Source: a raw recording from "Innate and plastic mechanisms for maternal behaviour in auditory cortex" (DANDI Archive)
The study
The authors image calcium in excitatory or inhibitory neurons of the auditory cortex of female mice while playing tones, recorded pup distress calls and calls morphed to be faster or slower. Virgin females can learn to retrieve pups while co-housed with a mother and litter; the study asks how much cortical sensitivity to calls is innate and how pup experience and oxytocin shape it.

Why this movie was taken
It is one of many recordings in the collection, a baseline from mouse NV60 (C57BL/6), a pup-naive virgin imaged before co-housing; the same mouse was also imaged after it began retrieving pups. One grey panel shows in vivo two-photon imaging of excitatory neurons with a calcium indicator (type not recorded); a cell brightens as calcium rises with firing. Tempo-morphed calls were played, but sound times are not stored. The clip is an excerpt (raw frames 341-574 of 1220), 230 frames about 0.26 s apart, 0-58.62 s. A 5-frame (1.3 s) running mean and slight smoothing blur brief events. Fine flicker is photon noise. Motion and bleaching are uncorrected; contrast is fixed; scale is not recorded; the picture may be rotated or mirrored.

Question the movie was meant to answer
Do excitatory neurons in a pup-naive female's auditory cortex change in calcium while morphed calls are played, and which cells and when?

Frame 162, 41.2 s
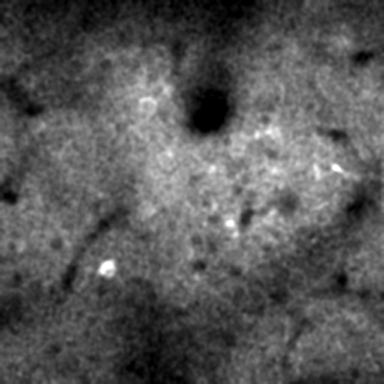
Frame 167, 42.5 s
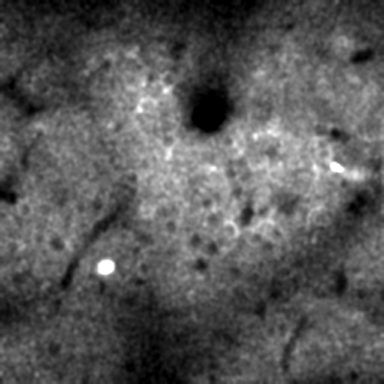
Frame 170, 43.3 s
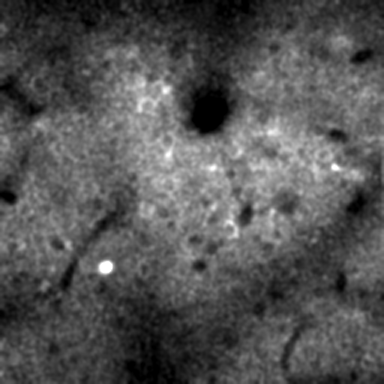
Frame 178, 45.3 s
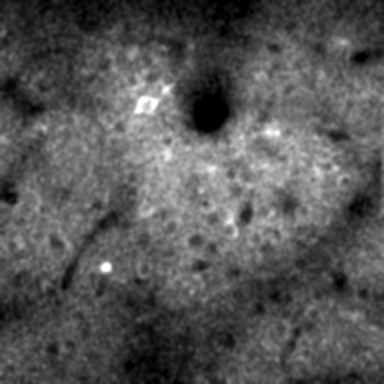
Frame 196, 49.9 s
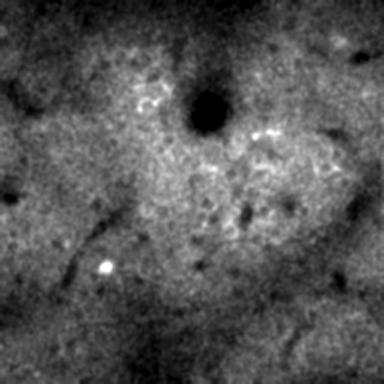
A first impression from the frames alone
Seconds-long intense plateau in a compact cell that shows no dark nucleus. Seen: the cell rises just before the visible shift at about 40.4 s, becomes a round, uniformly intense body, and stays intense until about 45-46 s although the plane had returned by 42.5 s. It dims to a low near 48 s, surges again at 49-50 s and fades by about 53 s. Other cells in the clip lose their signals in one to a few seconds. No dark centre is seen, unlike the many ring cells. Inference: repeated or prolonged spiking, or slow calcium clearance in a cell with unusual buffering or indicator filling its nucleus. Clipping, or a section that misses the nucleus, could also hide a ring.

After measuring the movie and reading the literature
Long bright cell event, stretched by display clipping
One auditory-cortex neuron in a pup-naive mouse brightened for about six seconds and again shortly afterwards; the flat top is largely a display limit, the signal beneath is real, and whether this cell clears calcium slowly or has an indicator-filled nucleus is unresolved.

A neuron that stays bright for seconds might be firing unusually, clearing calcium slowly, or carrying indicator in its nucleus. Deciding needs unclipped frames, a z-stack, and sound and movement times, and none is available. The test for a hidden nucleus that I could run, a closed dark-centred ring during image jolts, failed. The mechanism is therefore open.

What is seen: one cell begins to rise at 40.2 s, before the image match drops at 41.2 s, surges, dims by about 47.4 s and rises again at 49-50 s. The same cell has long events in the one other baseline clip of this field.

The flat top is mostly made by processing. Up to 142 pixels sit at the display limit, and the nearly unclipped surround is above half its peak for 1.3 s, followed by a low shoulder to about 46.3 s. Simulated averaging and clipping stretch a brief event with a 2 s decay to 4.4 s, not 6.4 s, so they explain much but not all. Excerpting cannot create the event.

Plane shifts contribute. The cell looks wider during jolts in both clips, whether bright or dim, and 8 of 11 of its signal peaks in this clip lie near image-match dips (p=0.014). In the second clip it is 3 of 6 (p=0.51), and 3 of 10 larger jolts across both clips brought almost no brightening. Depth shift alone is insufficient.

The absent nucleus is seen at rest even without clipping. A dark spot in frame 162 and a ring-like reconstruction hint that the plane merely grazes a cap of the soma, but this is not established.

Several measurements favour the first reader. In this clip this cell is the only one of 13 active sites with a run above 3 s. Its early decay, about 2.5 s, is slower than the roughly 0.6 s of two comparison cells. Its fast final fall cannot exclude slow clearance, because the running mean turns an instant drop into 0.65 s. Against slow clearance, its 50 s event falls in about 1.2 s. In three other mice such long runs occur at 18 of 74 active sites, so duration alone is not exceptional.

My preferred reading, at about 0.6, is strong ordinary activity in a grazed soma, exaggerated by jolt and display; a filled nucleus or slow clearance keeps about 0.22. The nearest opened paper, PMC9699699, already describes nucleus-filled neurons, and plane-shift artefacts are known. The record does not mention the event and the source paper could not be opened. What remains new is one cell in two clips.

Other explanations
Rival 1: indicator-filled nucleus and/or slow calcium clearance. For: solid when unclipped at rest; slower early fall than two comparison cells; the only site of 13 in this clip with a run above 3 s; closed-ring test failed. Against: its 50 s event falls in about 1.2 s; resting brightness is low; ring-like hints in jolts. About 0.22.

Rival 2: depth shift alone. For: coupling and widening above. Against: rise precedes the match drop; shoulder outlasts it; some jolts bring no brightening. About 0.05 as sole cause; very probably contributes.

Rival 3: prolonged response to the morphed calls, or to movement/arousal. For: several cells brighten together near 33, 42 and 50 s. Untestable without sound or movement times; it concerns the trigger and can coexist with the best explanation.

Rival 4: another cell type. For: compact body. Against: angular outline in jolts, repeated events; no marker. About 0.05. Remaining probability: combinations not separable here.

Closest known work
Nearest: PMC9699699 (opened): long-term GCaMP expression gives nucleus-filled neurons in vivo with weaker sensory responses, and wider calcium oscillations in culture. Same: the condition the first reader proposed. Different: here filling is unproven, the cell is strongly active and the indicator unknown.

PMC7318612 (opened): axial shifts of several micrometres change two-photon brightness and can mimic activity. Same: plane shifts coincide with brightening. Different: synaptic boutons, described as more affected than larger structures.

PMC8060029 (opened): spikes against GCaMP6 fluorescence in layer 2/3 neurons; peak size rises with spike number and decay depends on indicator. Same: an ordinary route to large events. Different: visual cortex, known indicator, electrical recording.

PMC8387235 (opened): auditory-cortex photometry with GCaMP6s in co-housed virgins; no single-cell plateaus in the passages read.

PMC13247236 (abstract only): plateau-like events in CA1; not tested here.

Left as new: only that this one neuron shows such events in two clips.

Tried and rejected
Photon noise: rejected, many frames and recurrent. Lateral drift: rejected, 0.2 px or less at 41-42.5 s. Background brightening: surround stays at 87-98 grey levels. Clipping as the cause of the missing nucleus: insufficient. My earlier argument that the fast final fall excludes slow clearance: withdrawn, since averaging alone gives 0.65 s. My earlier claim that long events are common: narrowed to the other mice; uncommon in this mouse. Closed-ring test: negative, though it found a visible ring cell (margin 99, below the single-frame null maximum of 215, so it is weak for one-frame reconstructions). First dip run gave no output, rerun. First averaging simulation in a check was faulty (included the rising edge) and is replaced by a check. Tail fits use few points and vary by method. Cross-day matching failed.

